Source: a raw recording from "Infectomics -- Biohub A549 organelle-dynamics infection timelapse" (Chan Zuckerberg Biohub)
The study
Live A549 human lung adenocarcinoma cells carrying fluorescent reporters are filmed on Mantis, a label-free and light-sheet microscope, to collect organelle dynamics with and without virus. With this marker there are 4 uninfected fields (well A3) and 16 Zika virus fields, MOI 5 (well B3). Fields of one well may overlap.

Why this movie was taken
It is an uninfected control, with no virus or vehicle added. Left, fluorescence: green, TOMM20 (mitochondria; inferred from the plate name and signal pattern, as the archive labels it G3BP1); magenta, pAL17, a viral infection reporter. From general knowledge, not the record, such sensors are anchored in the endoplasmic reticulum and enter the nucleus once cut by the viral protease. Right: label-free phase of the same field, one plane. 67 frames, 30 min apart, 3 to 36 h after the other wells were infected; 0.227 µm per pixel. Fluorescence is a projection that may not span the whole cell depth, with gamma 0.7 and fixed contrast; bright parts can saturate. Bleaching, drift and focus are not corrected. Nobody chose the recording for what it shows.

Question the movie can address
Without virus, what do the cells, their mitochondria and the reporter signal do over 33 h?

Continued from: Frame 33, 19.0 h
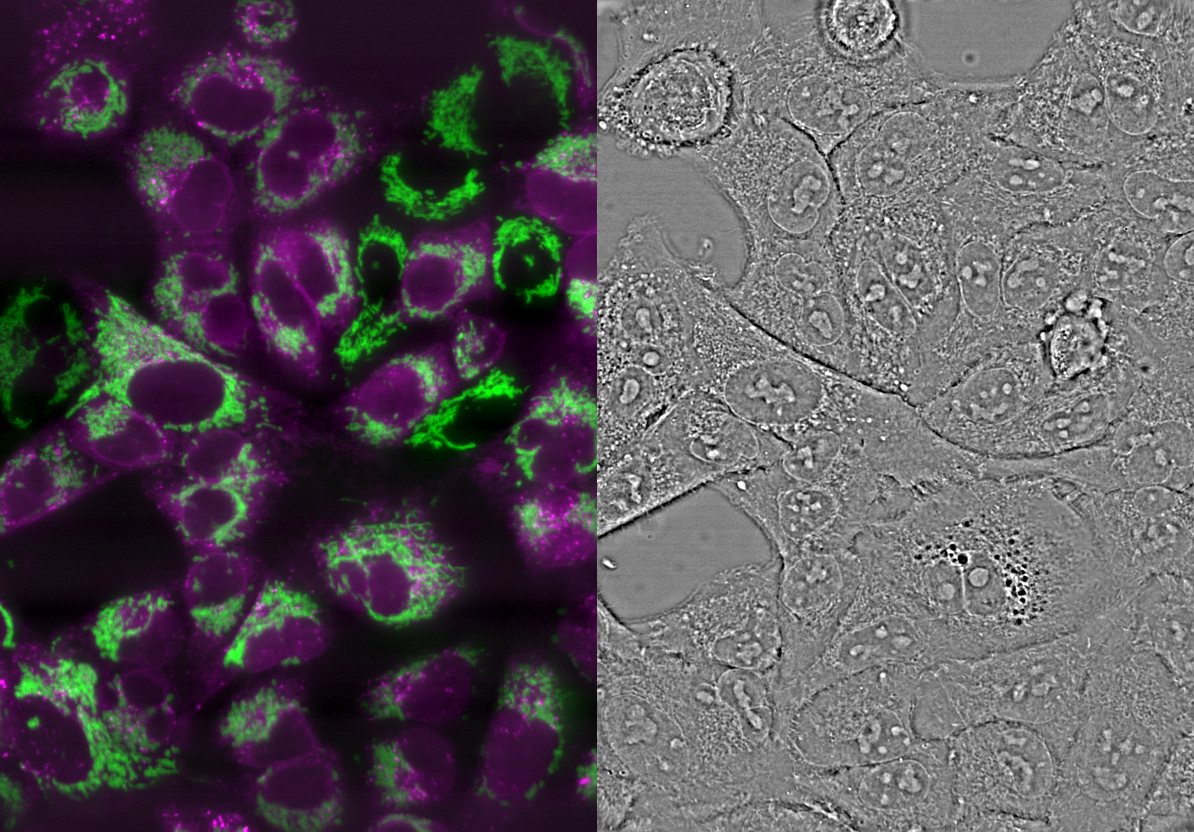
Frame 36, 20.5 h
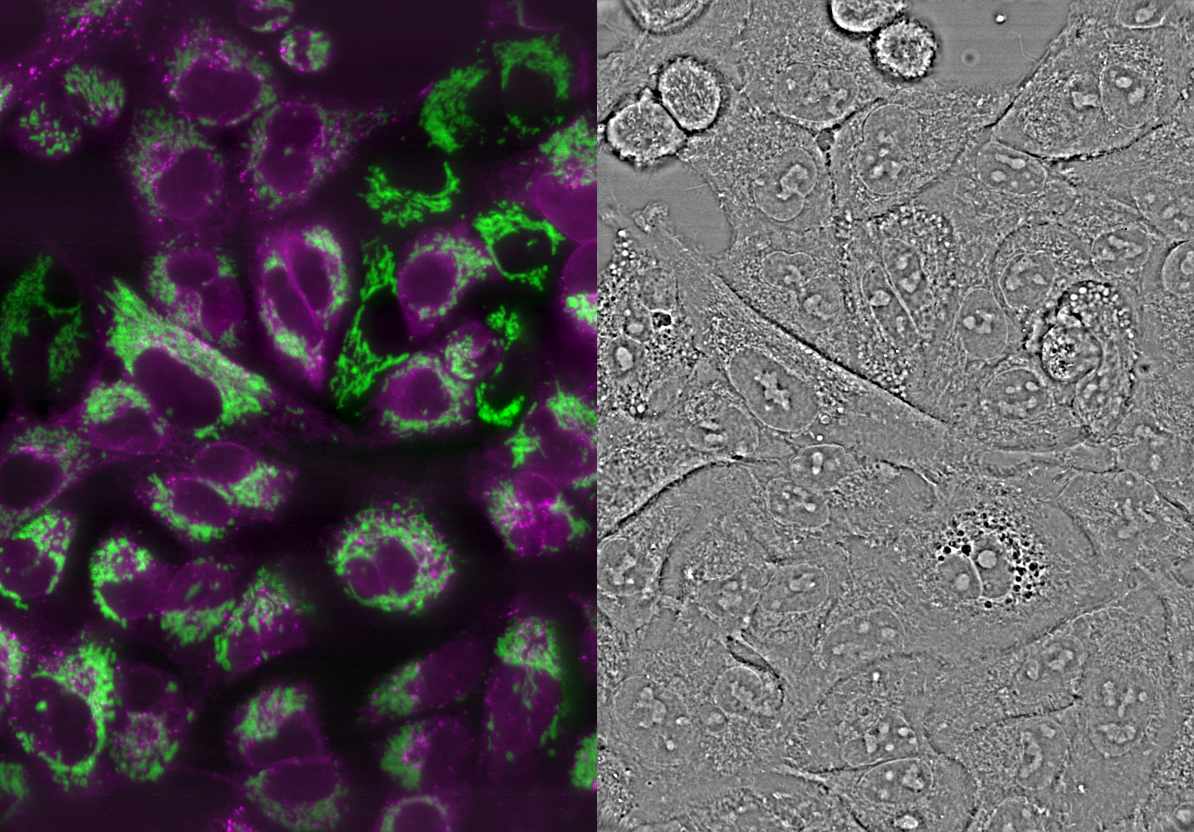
Two cells at the sheet's upper edge complete mitosis, so their rounding was mitotic. The rounder one still looks like a single sphere at 19.5 h, blebs vigorously at 20.0 h and is two bodies by 20.5 h. Its contracted neighbour becomes a smooth sphere by 19.5 h and is also two by 20.5 h, each body holding its own mitochondria.

The lower gap shrinks to a small oval by 20.0 h and closes by 20.5 h as bordering cells spread inward, probably by lamellipodial advance. The upper gap stays open.

The compact body stretches by 20.0 h, then rounds within a vesicle-rich curve of its reporter-poor neighbour. That neighbour's mitochondria now lie in two clusters around it, suggesting wrapping or engulfment, although overlap could look similar. The compact body keeps TOMM20.

In the undivided cleft-nucleus cell, dark vacuoles multiply and enlarge around the nuclei while mitochondria draw into a tighter ring with fewer long outward threads. Stress or altered endosomal traffic is possible without virus.

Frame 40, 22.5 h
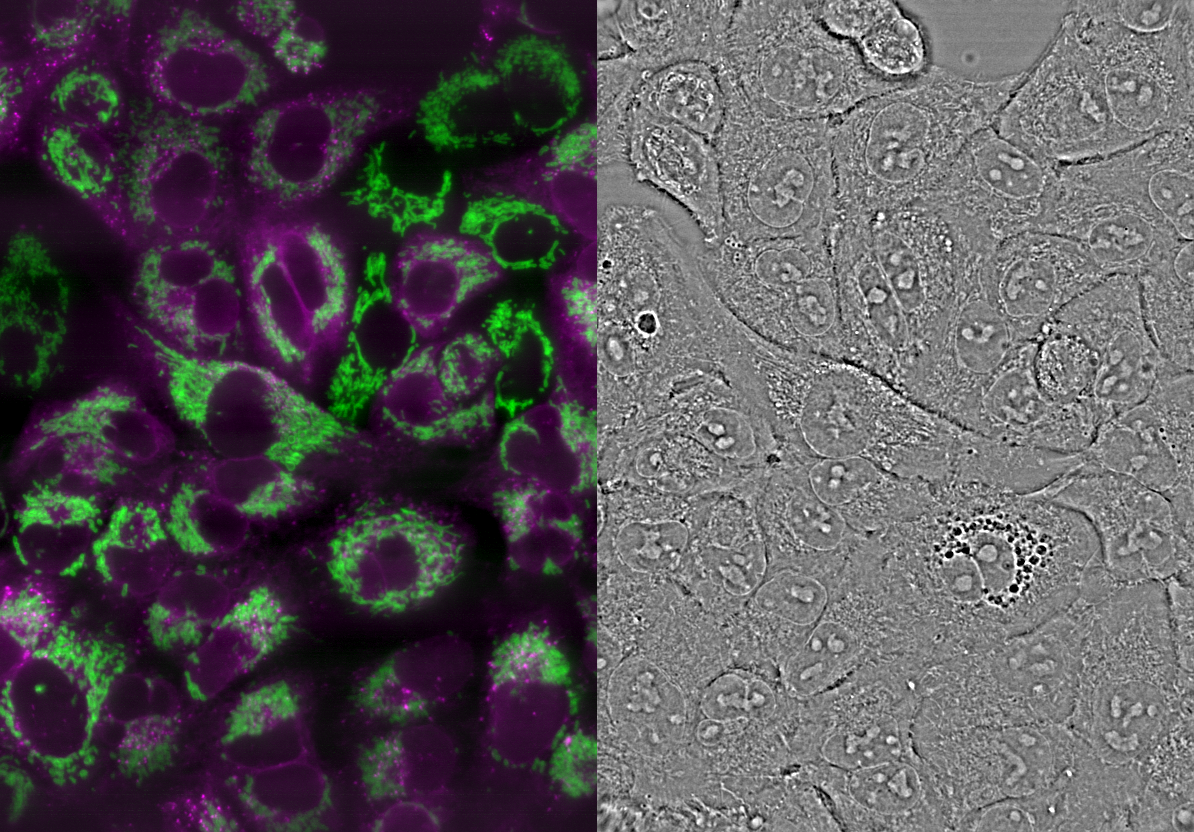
The uninfected sheet keeps dividing and rearranging. At its left edge, a flat cell contracts by 21.0 h and is two rounded bodies by 21.5 h, so it probably divided within one frame interval. The body that stays in the field still looks rough at 22.0 h and is spreading by 22.5 h. The upper-left daughters also flatten, from 21.0 h, and by 22.5 h they have reduced the gap between themselves and the large spindle-shaped cell to a sliver. The gap at the top edge persists, and the pair beside it remains rounded, so re-spreading speed varies.

The spindle-shaped cell shortens its trailing side as its nucleus moves away from the closing gap. Its mitochondria redistribute around both sides of the nucleus, probably carried by cytoskeletal remodelling.

The compact body rounds up and keeps TOMM20. Its neighbour loses the vesicle-rich curve and its two mitochondrial clusters rejoin around its dark nucleus, which weakens my engulfment reading and favours contact or overlap. In the undivided cleft-nucleus cell, vacuoles persist, yet mitochondria extend longer threads again by 22.0 h, so the tightening was reversible.

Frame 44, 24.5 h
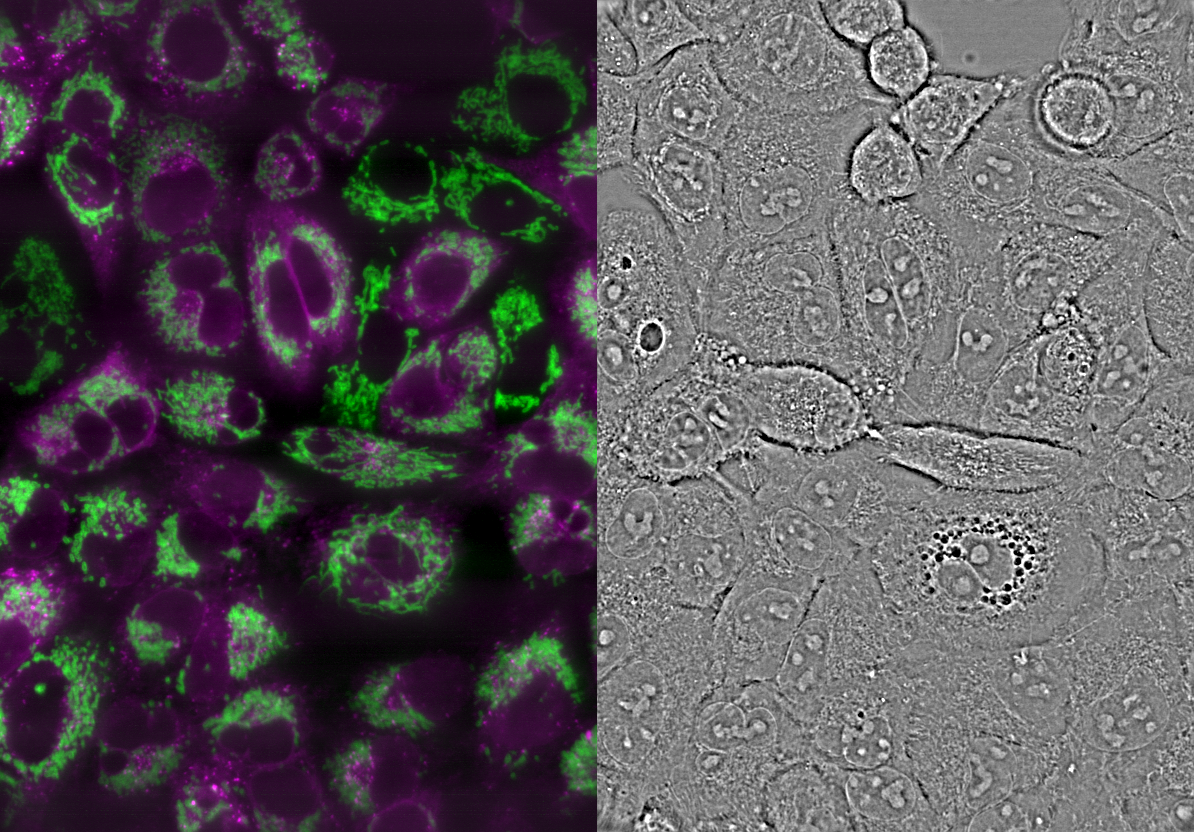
The large spindle-shaped cell divides without ever becoming a full sphere. Its nucleus is still bounded at 23.0 h. By 23.5 h its margins retract to long tails, its mitochondrial threads become short fragments, and they spread across the former nuclear area, probably as the envelope breaks down. At 24.0 h it is a bulb with one tail, presumably because adhesion holds that end. By 24.5 h two elongated daughters meet at a bright point, perhaps a midbody, and their small nuclei are still reporter-poor.

At the upper gap, one cell contracts by 23.5 h, is barrel-shaped at 24.0 h and is two by 24.5 h. A reporter-poor cell to its right is round from 23.5 h and remains so, probably in mitosis. The older top-edge pair is still rounded about 4 h after dividing, unusually slow spreading here.

The compact body becomes angular, then flatter, with mitochondria less ring-like, favouring a live cell that is attaching. The cleft-nucleus cell keeps its vacuoles and does not divide.

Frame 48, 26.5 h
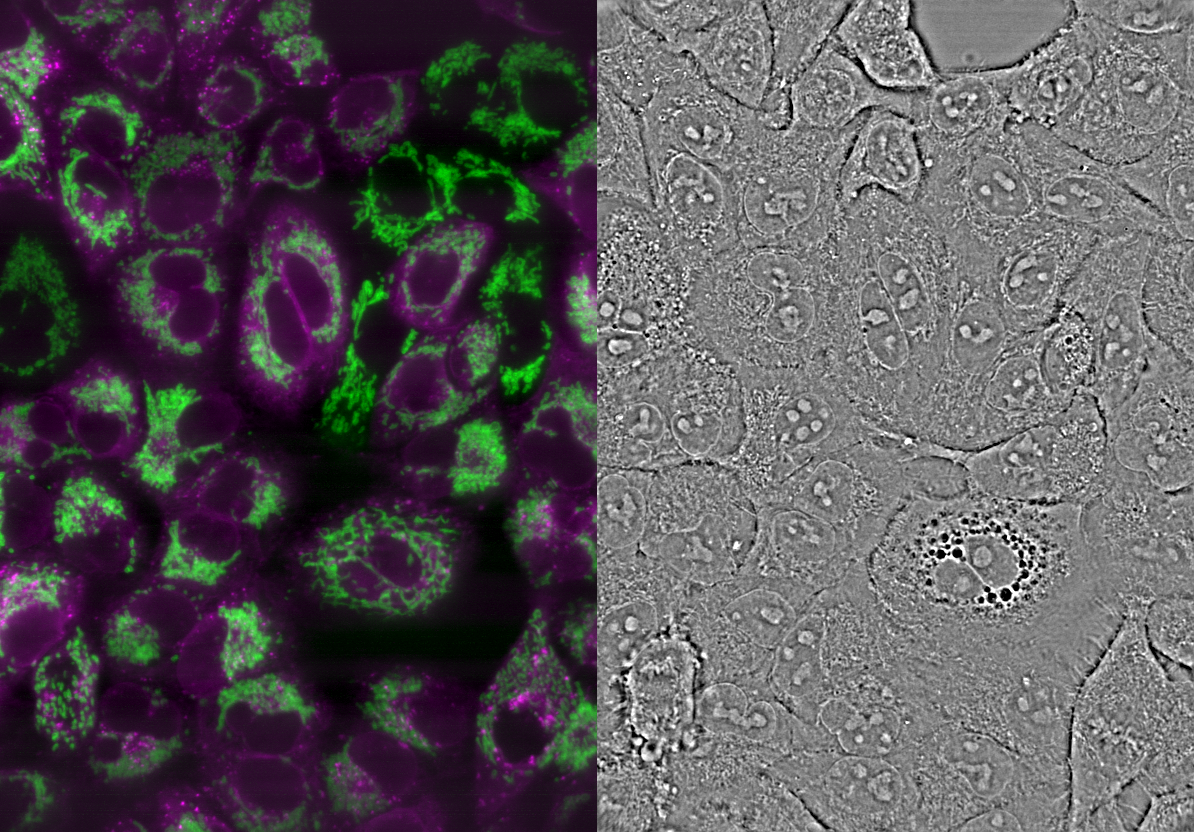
The sheet keeps cycling, and the spindle-shaped cell's daughters recover fast. By 25.0 h their nuclei have enlarged and carry reporter. Their mitochondria then cluster on the sides facing away from each other, probably because the centrosomes that organise their microtubules inherit the old spindle-pole positions.

The reporter-poor round cell near the upper gap is two bodies by 25.0 h and spreads by 26.5 h, confirming mitosis. At the upper edge, another cell contracts at 25.0 h, is spherical at 25.5 h, divides by 26.0 h and is already re-spreading at 26.5 h. The slow top-edge pair stays rounded to 26.0 h, then begins flattening.

Two lower cells draw in by 26.0 h. The left one becomes compact and blebbed, its mitochondria short fragments, probably entering mitosis. The right one stays flat and angular, yet it too is in mitosis: its nuclear outline gives way to rod-like bodies at 26.0 h, and by 26.5 h a central zone poor in TOMM20 and reporter has replaced its reporter-filled nucleus. Like the spindle-shaped cell, it enters mitosis without becoming a sphere.

A left-edge cell loses its large vacuoles by 26.0 h and looks granular, perhaps through vacuole fragmentation or emptying. The cleft-nucleus cell's vacuoles persist while mitochondrial threads run along its cleft.

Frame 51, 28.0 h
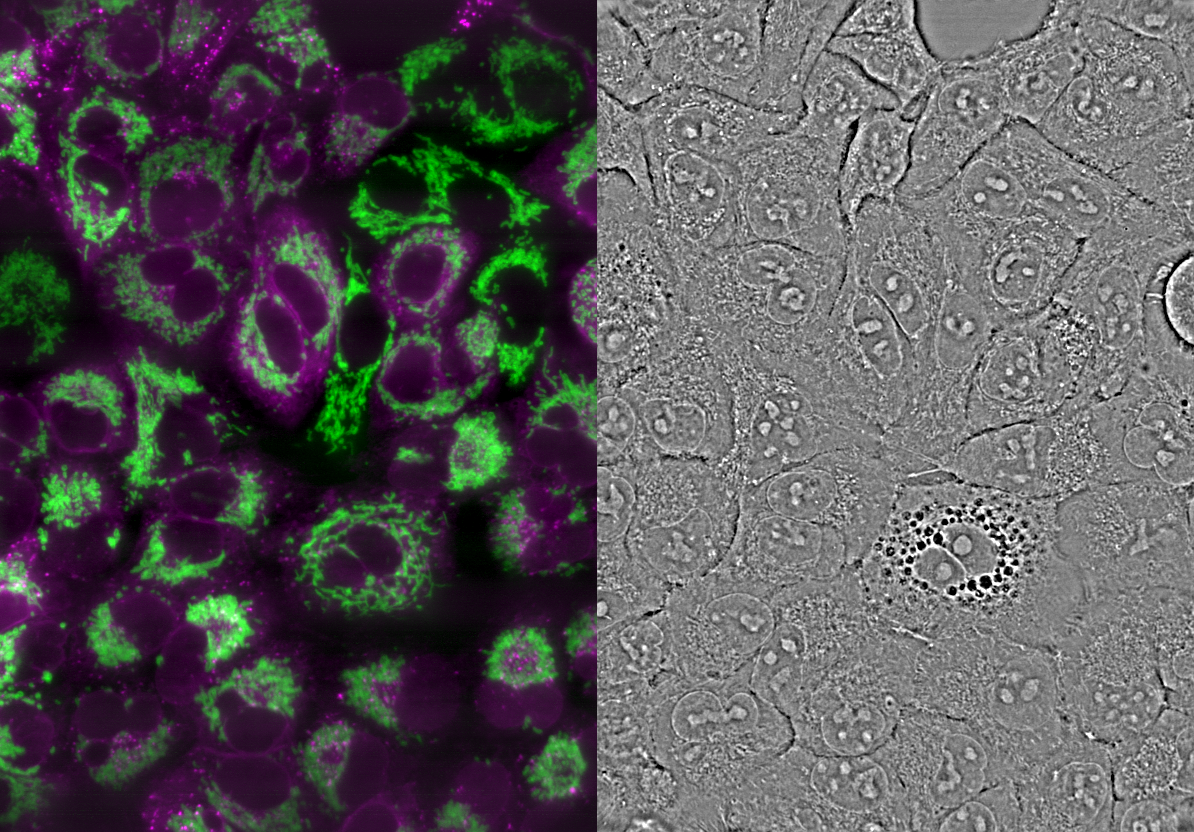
Mitosis continues in a nearly confluent sheet. The blebbed lower-left cell divides within one frame interval: scattered mitochondrial fragments at 26.5 h become two separate rings by 27.0 h, and the daughters lie flat by 27.5 h. The lower-right angular cell divides too, without ever becoming a sphere: its single reporter-poor centre at 26.5 h becomes two nuclei, each ringed by mitochondria, at 27.0 h, with nucleoli visible by 27.5 h. One daughter's nuclear region rises in that half hour from about a third of the cytoplasmic reporter level to nearly equal it. The cell stayed flat, so a loss of rounding cannot explain the change, and entry of reporter into the new nucleus, without virus, is likely. At the right edge, a cell becomes a smooth sphere between 27.5 and 28.0 h, probably entering mitosis.

The upper gap narrows as a bordering cell spreads and enlarges.

In one flat cell on the left, mitochondria are short rods and rounded or ring-like pieces throughout, as they have been for several hours, so this is a persistent state rather than early mitotic fission. Stress, perhaps from repeated illumination, could explain it.

In the undivided cleft-nucleus cell, vacuoles now encircle the nuclei more completely as mitochondria tighten again, suggesting organelle crowding. The compact body keeps TOMM20 but loses its sharp outline, which favours flattening, although overlap remains possible.

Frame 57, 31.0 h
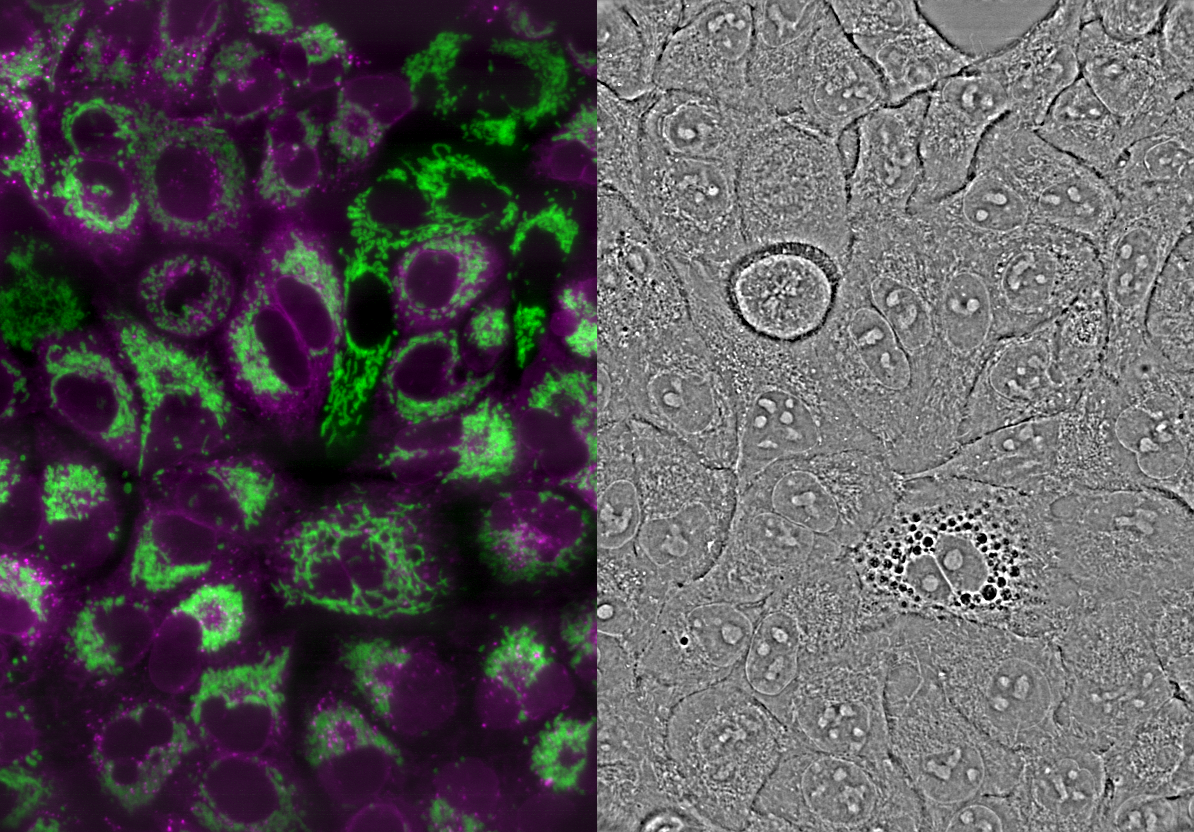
The nearly confluent sheet is still entering mitosis. A cell left of the close-lying central pair is flat until 30.5 h and a smooth sphere by 31.0 h. Inside, rod-like bodies radiate in a rosette, probably condensed chromosomes in prometaphase, while TOMM20 marks short mitochondrial fragments mostly around them. Before rounding, this cell showed two abutting nuclear profiles, so it was probably lobed or binucleate, although two overlapping cells are possible. If so, a divided nucleus does not itself prevent mitosis, and something else may hold back the vacuolated cleft-nucleus cell.

The right-edge sphere flattens by about 29.5 h; whether it divided is hidden beyond the field. The reporter-poor cell beside it narrows into a spindle with mitochondria at both ends, probably squeezed as neighbours re-spread.

The cleft-nucleus cell keeps its vacuoles and remains undivided, but its mitochondria loosen again into longer threads, so the renewed tightening was also reversible. The compact body still keeps TOMM20.

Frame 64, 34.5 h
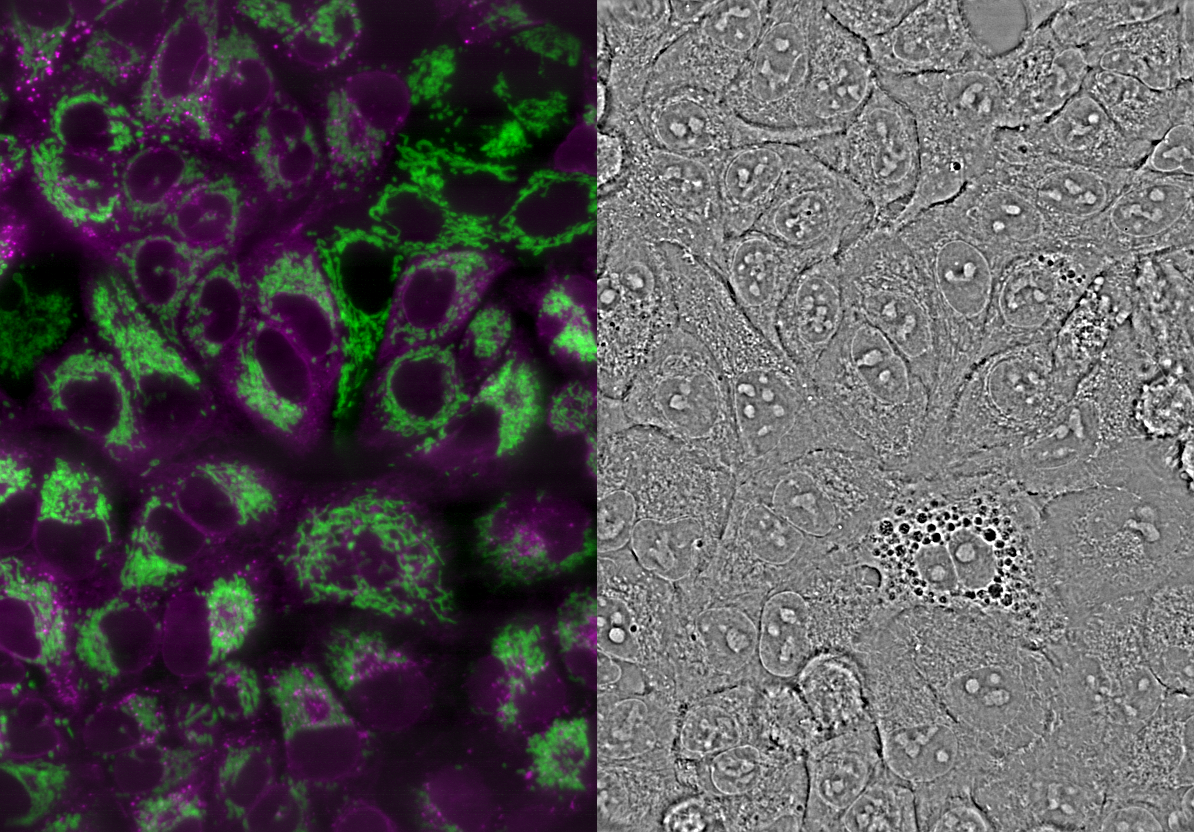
Mitosis continues as crowding increases. The rosette cell elongates and blebs by 31.5 h and is two daughters by 32.0 h, confirming mitosis; no third daughter is evident. The large cell above is a sphere at 31.5 h, with pAL17 puncta gathered inside, is dividing at 32.0 h and forms flat daughters by 33.0 h. Both new pairs regain clear nuclei carrying reporter, again without virus. In the lower sheet, two spheres at 32.0 h divide by 33.0 h, and another, round at 33.5 h, is blebbing in two bodies at 34.5 h. One of those two spheres had a constricted nucleus beside a small separate one, so an irregular nucleus does not bar division here either. A reporter-poor cell near the upper gap also rounds at 32.5 h, and by 33.5 h two mitochondrial rings surround nuclei that stay dark, so division again adds no nuclear signal where the sensor is scarce.

The reporter-poor spindle draws its trailing mitochondria back by 33.0 h and its nucleus moves toward similar cells, so the squeezing was temporary. Spreading cells nearly close the upper gap.

The compact body becomes refractile and lobed again by 33.0–34.0 h yet keeps TOMM20, so my flattening reading at 28.0 h was premature. The undivided cleft-nucleus cell packs its vacuoles into a denser crown, while its threaded mitochondrial network persists.

